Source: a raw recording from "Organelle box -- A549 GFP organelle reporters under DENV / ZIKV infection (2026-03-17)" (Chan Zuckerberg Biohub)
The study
Live human A549 lung adenocarcinoma cells, with one GFP-tagged organelle marker per well, were imaged in 3D every 6 h on a spinning-disk confocal in two uninfected wells, one dengue-infected well and one Zika-infected well. The collection allows organelle markers to be compared between infected and uninfected cells.

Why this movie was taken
It is one of 17 uninfected control fields for this marker (wells A5 and B5; this one is B5). No virus was added. Left: GFP-tagged G3BP1, a marker for stress granules, as a maximum projection that may not span the whole cell depth, shown with gamma 0.7; the brightest parts can saturate. Right: label-free phase, one plane of the same field. There are 5 frames, at 0, 6, 12, 18 and 24 h after the first frame; 0.353 µm per pixel. Contrast is fixed across the movies of this marker, with no correction for bleaching, drift or focus. Cells can move, divide or detach unseen between frames. Fields of one well may overlap. The field was not chosen for what it shows and may be uneventful.

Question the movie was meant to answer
Without virus, how is G3BP1 distributed in the cells, and do its distribution, the cells' shape or their number change over 24 h?

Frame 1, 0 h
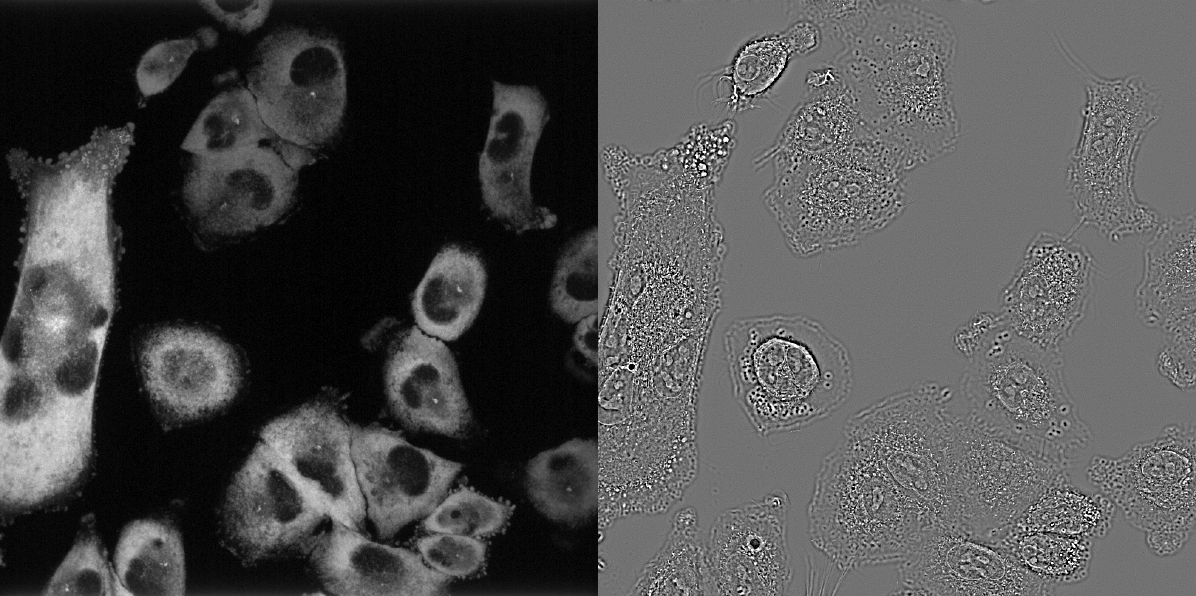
These A549 lung epithelial cells carry GFP-tagged G3BP1, an RNA-binding protein that normally stays dispersed through the cytosol. From other work, when stress stalls translation initiation and ribosomes run off their mRNAs, the exposed RNA lets G3BP1 condense with it into stress granules, usually many bright foci per cell. Flaviviruses are known to interfere with this response [PMC6613768], so this virus-free well shows what 24 h of ordinary culture does to the marker.

At the start the cells look unstressed. G3BP1 fills the cytoplasm almost evenly and is largely excluded from nuclei, which stand out as dark ovals, several of them already lobed or double, and no cell holds a field of granules. Several cells have one or two small bright dots near the nucleus; these are too few for a typical stress response, and their identity is unknown.

Most cells are spread and flat, in small islands with free space around them. One giant cell contains several nuclei around a brighter central patch, probably after failed cytokinesis or fusion; its stronger signal may reflect thickness as well as expression. Beside it, a cell has a raised, rounded centre and G3BP1 signal across its nuclear region. Phase shows nuclear outlines with nucleoli inside that centre, probably two nuclei pressed together, so the cell is in interphase and cytoplasm lying over the nuclei best explains the signal in this projection.

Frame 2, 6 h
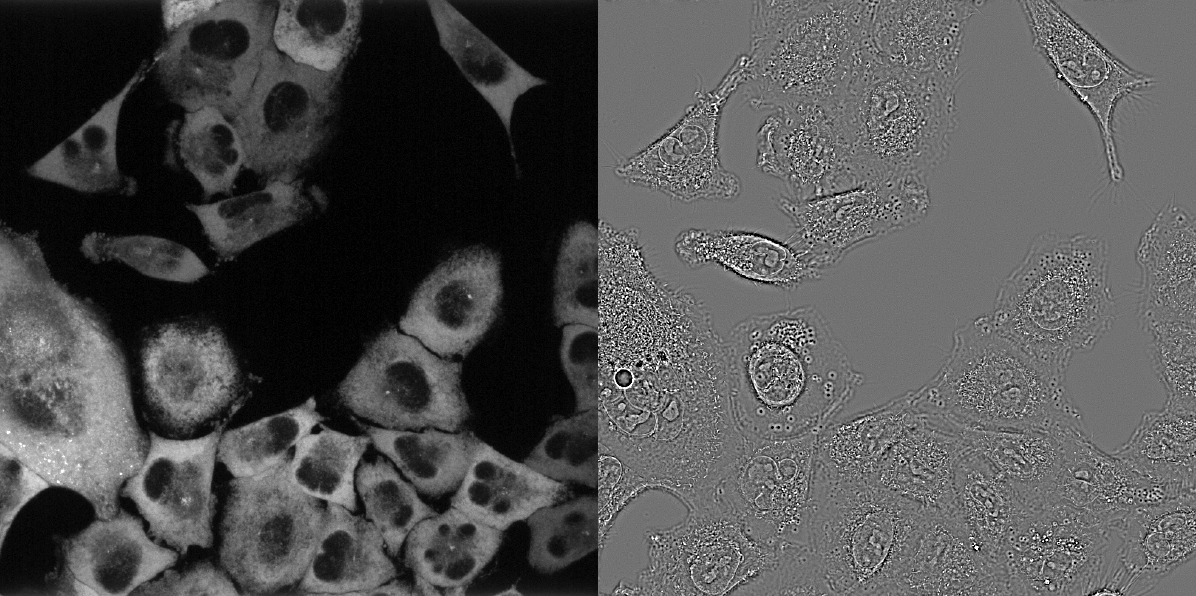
The giant multinucleated cell has formed G3BP1 foci without any virus: about three dozen bright puncta now dot its cytoplasm, mostly along one margin, where the signal was smooth at 0 h. They could be stress granules, since G3BP1 condensation depends on concentration [PMC10824102] and this cell has strong signal, but reporter aggregates or vesicles are also possible. Its dispersed signal is no stronger than before, so nothing in view points to a rise in G3BP1 as the trigger. Its neighbours keep diffuse cytoplasmic G3BP1 with at most a few perinuclear dots, so this is one cell's response and not stress across the well.

The raised cell beside it still has a rounded centre, and its nuclear outlines persist in phase, so it remains in interphase.

Elsewhere the cells have migrated and changed shape, and the lower island is now more crowded. Division, immigration or both could explain this, as no division was caught. Several nuclei there are lobed or multiple, possibly from faulty mitoses; one cell carries a whole ring of nuclear lobes around a central G3BP1 dot.

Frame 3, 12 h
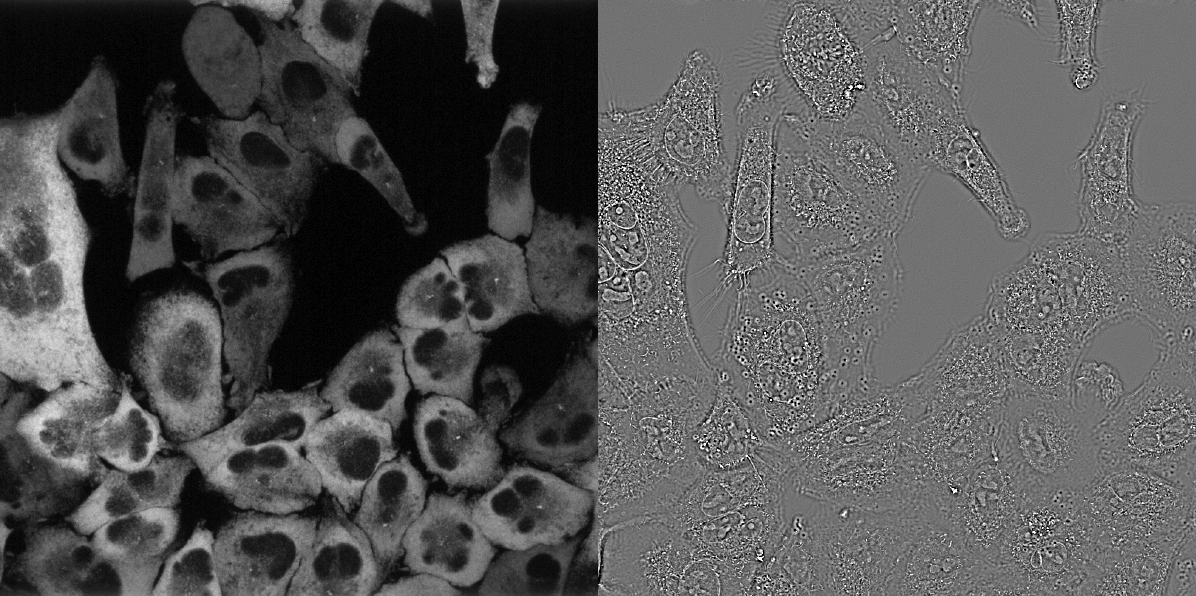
The giant cell has lost its G3BP1 foci: the cytoplasm in view, including the margin below the nuclei, is nearly smooth again, with its clustered nuclei now clear as dark ovals. Stress granules can dissolve within hours once translation recovers, so this fits a transient, reversible condensation better than permanent aggregates. However, the cell has shifted and part lies outside the field, so foci may persist unseen.

Its raised neighbour has spread into an elongated cell, and phase now resolves two oval nuclei, so it is binucleate, a likely product of failed cytokinesis or fusion.

Division is now caught. Near the top, one smooth oval cell has G3BP1 throughout because its nuclear envelope no longer excludes it. In phase its centre holds condensed, rod-like chromosomes gathered in a broad band, which also shows as a faint gap in the G3BP1 signal, so it is in prometaphase or metaphase although not fully rounded. It carries no field of granules.

The lower and right-hand islands have gained cells and now meet. Two adjacent pairs with lobed nuclei facing each other could be recent daughters, though their divisions were not seen. Other cells keep diffuse G3BP1 with a few small dots, so crowding has not triggered widespread granules.

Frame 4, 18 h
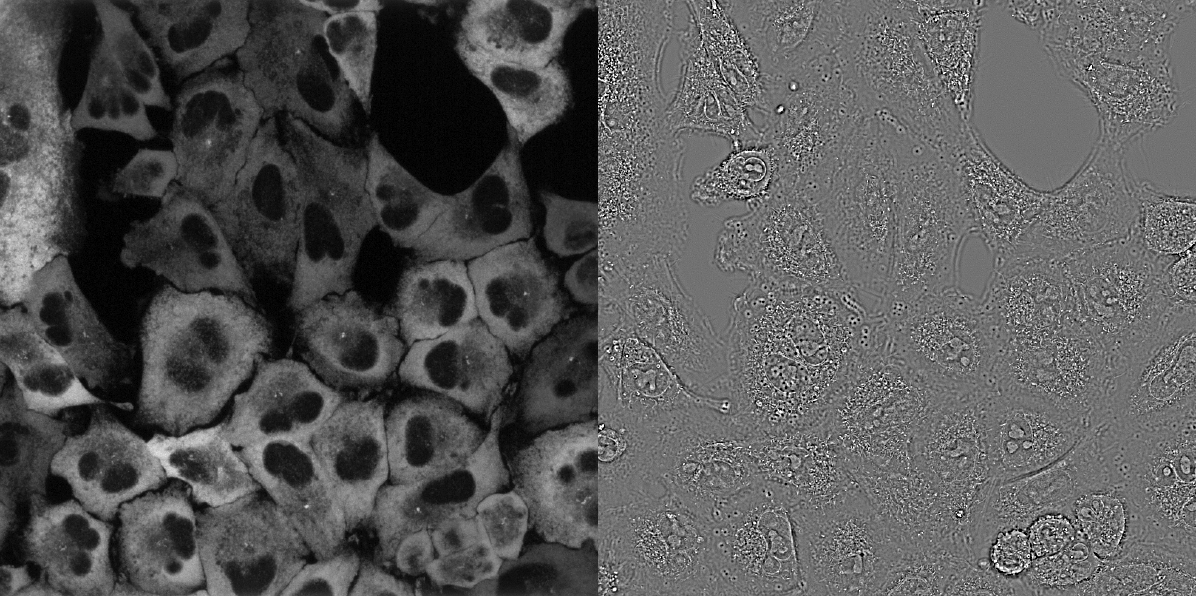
The culture is closing into a near-continuous sheet, and G3BP1 remains dispersed through it. Cells have spread, migrated and divided into the free space, leaving the largest gaps toward the upper right. Many cells now meet along straight borders, so even close packing has not triggered granule formation; they carry only the few small dots seen from the start.

The giant cell lies largely outside the field. Its visible cytoplasm is mottled but has no field of bright foci, which supports dissolution without proving it. Its binucleate neighbour has flattened and broadened, and its two nuclei now show as separate shadows in the G3BP1 signal.

The mitotic cell near the top is no longer recognizable. It has probably finished dividing, but with 6 h unseen its daughters cannot be picked out.

In the lower right, four small cells holding G3BP1 lie close to where the cell with a ring of nuclear lobes was at 12 h. Two are still round and refractile; the other two are flattening, and phase shows several small nuclei re-formed in at least one. This fits a recent multipolar division of that cell better than dying cells. In other cancer lines, polyploid cells often divide into three or four daughters [PMC6721694]. The division itself was not seen.

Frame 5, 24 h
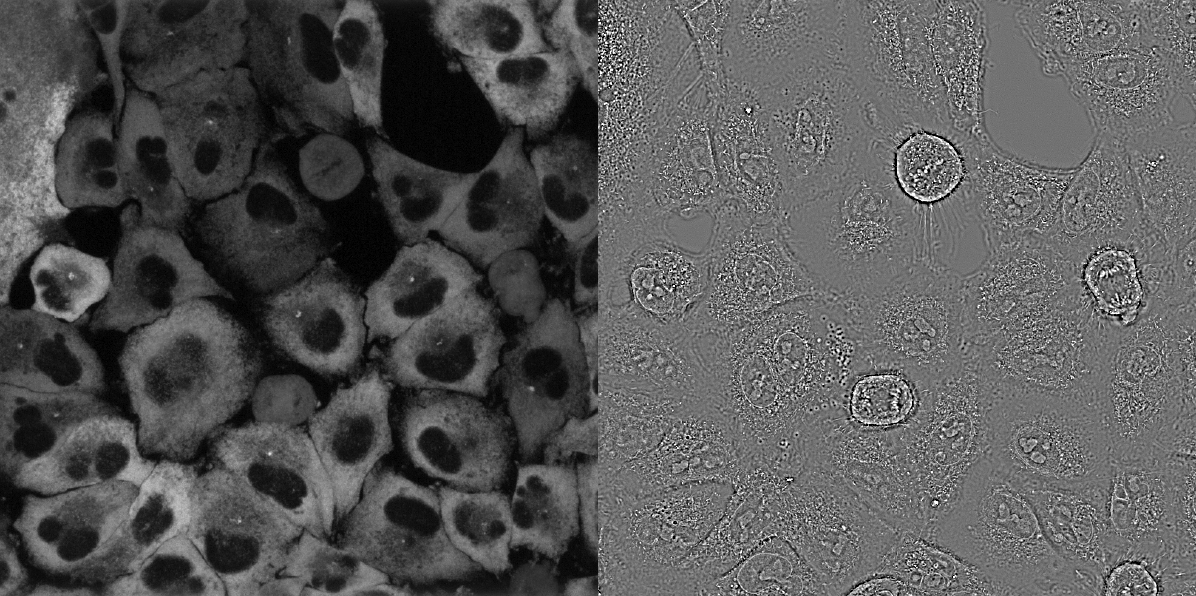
Division is now widespread, so proliferation contributes clearly to the crowding. Four cells have rounded up, one cut by the field's edge, and their G3BP1 spreads throughout because the nuclear envelope no longer excludes it. In phase, the uppermost has a narrow chromosome band suggesting metaphase, also visible as a thin gap in G3BP1, with retraction fibres reaching into the space it vacated. The one beside the large, binucleate cell has two separated chromosome bars, also faint gaps in G3BP1, which fits anaphase; the right-hand one is probably in anaphase too. The edge cell shows chromosome-like bodies but is too incomplete to stage. None shows granules.

The lower-right cluster of four small cells is gone as such, and small, flat cells with lobed nuclei occupy that area. Respreading daughters of an abnormal division remain likelier than dying cells, though I cannot trace them.

The giant cell's visible part remains free of bright foci. Across 24 h without virus, G3BP1 stayed diffuse with a few small dots; only that cell formed many foci, seen once, while the culture became denser.

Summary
G3BP1 is an RNA-binding protein that stays dispersed in the cytosol while translation runs normally. From other work, mRNAs released when translation initiation stalls drive its condensation into stress granules [PMC10824102]. In these virus-free A549 cells it stayed almost entirely dispersed. At 0 h flat cells in separate islands carried diffuse cytoplasmic G3BP1, largely excluded from nuclei, with one or two small dots in some. At 6 h one giant multinucleated cell held about three dozen foci while its neighbours did not; by 12 h its visible cytoplasm was nearly smooth, although the cell was leaving the field. Meanwhile, cells spread, migrated and filled the free space, forming a near-continuous sheet by 18 h without widespread granules. Division was caught at 12 h, in one cell with condensed chromosomes, and at 24 h, when four rounded cells had G3BP1 throughout and phase showed a probable metaphase and one or two anaphases. Division therefore contributes to the growing density, probably alongside migration into the field.

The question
Partly answered. Without virus, G3BP1 is diffuse in the cytoplasm and low in nuclei, with a few small dots, in nearly every cell in all five frames. The exceptions are the giant cell's foci (6 h only) and mitotic cells with G3BP1 throughout (one at 12 h, four rounded cells at 24 h). Cell number in the field roughly doubles, from about 21 to about 44 by eye including cells cut by the edge; cells and their processes cover about 44% of it at 0 h and 82% at 24 h, with straighter shared borders. Three other uninfected fields also kept diffuse G3BP1, apart from one ordinary-sized cell with many foci at 18 h in one of them, so foci without virus are rare but not unique to the giant cell. Six-hour gaps could hide brief granules, divisions and deaths; migration also affects the count, and four fields are too few for a rate.

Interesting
1. The giant cell's foci appeared and vanished within 12 h. They may be stress granules; high G3BP1 or the cell's abnormal state could favour them, but the focus-bearing cell in another uninfected field was neither giant nor unusually bright in its dispersed signal. I am confident they formed, less so of their identity or full dissolution. Imaging every few minutes, TIA1 and poly(A) RNA staining, and cycloheximide, which dissolves true stress granules, would test this.

2. Many nuclei are lobed or multiple, from 0 h and in the other uninfected fields too. At 18 h four small cells lay where a cell with a ring of nuclear lobes had been, and by 24 h small flat cells lay there. Faulty or multipolar mitoses could explain both; the nuclear shapes are clear, the cause a guess. Histone and centrosome markers imaged every 5 min, with parental A549 as a control for the reporter, would test it.

3. One or two dots recur near many nuclei, through crowding. They could be small G3BP1 condensates, processing bodies, centrosome-associated protein or vesicles. I am fairly sure they recur, but unsure of their identity. DCP1A, pericentrin and LAMP1 co-staining would separate these.

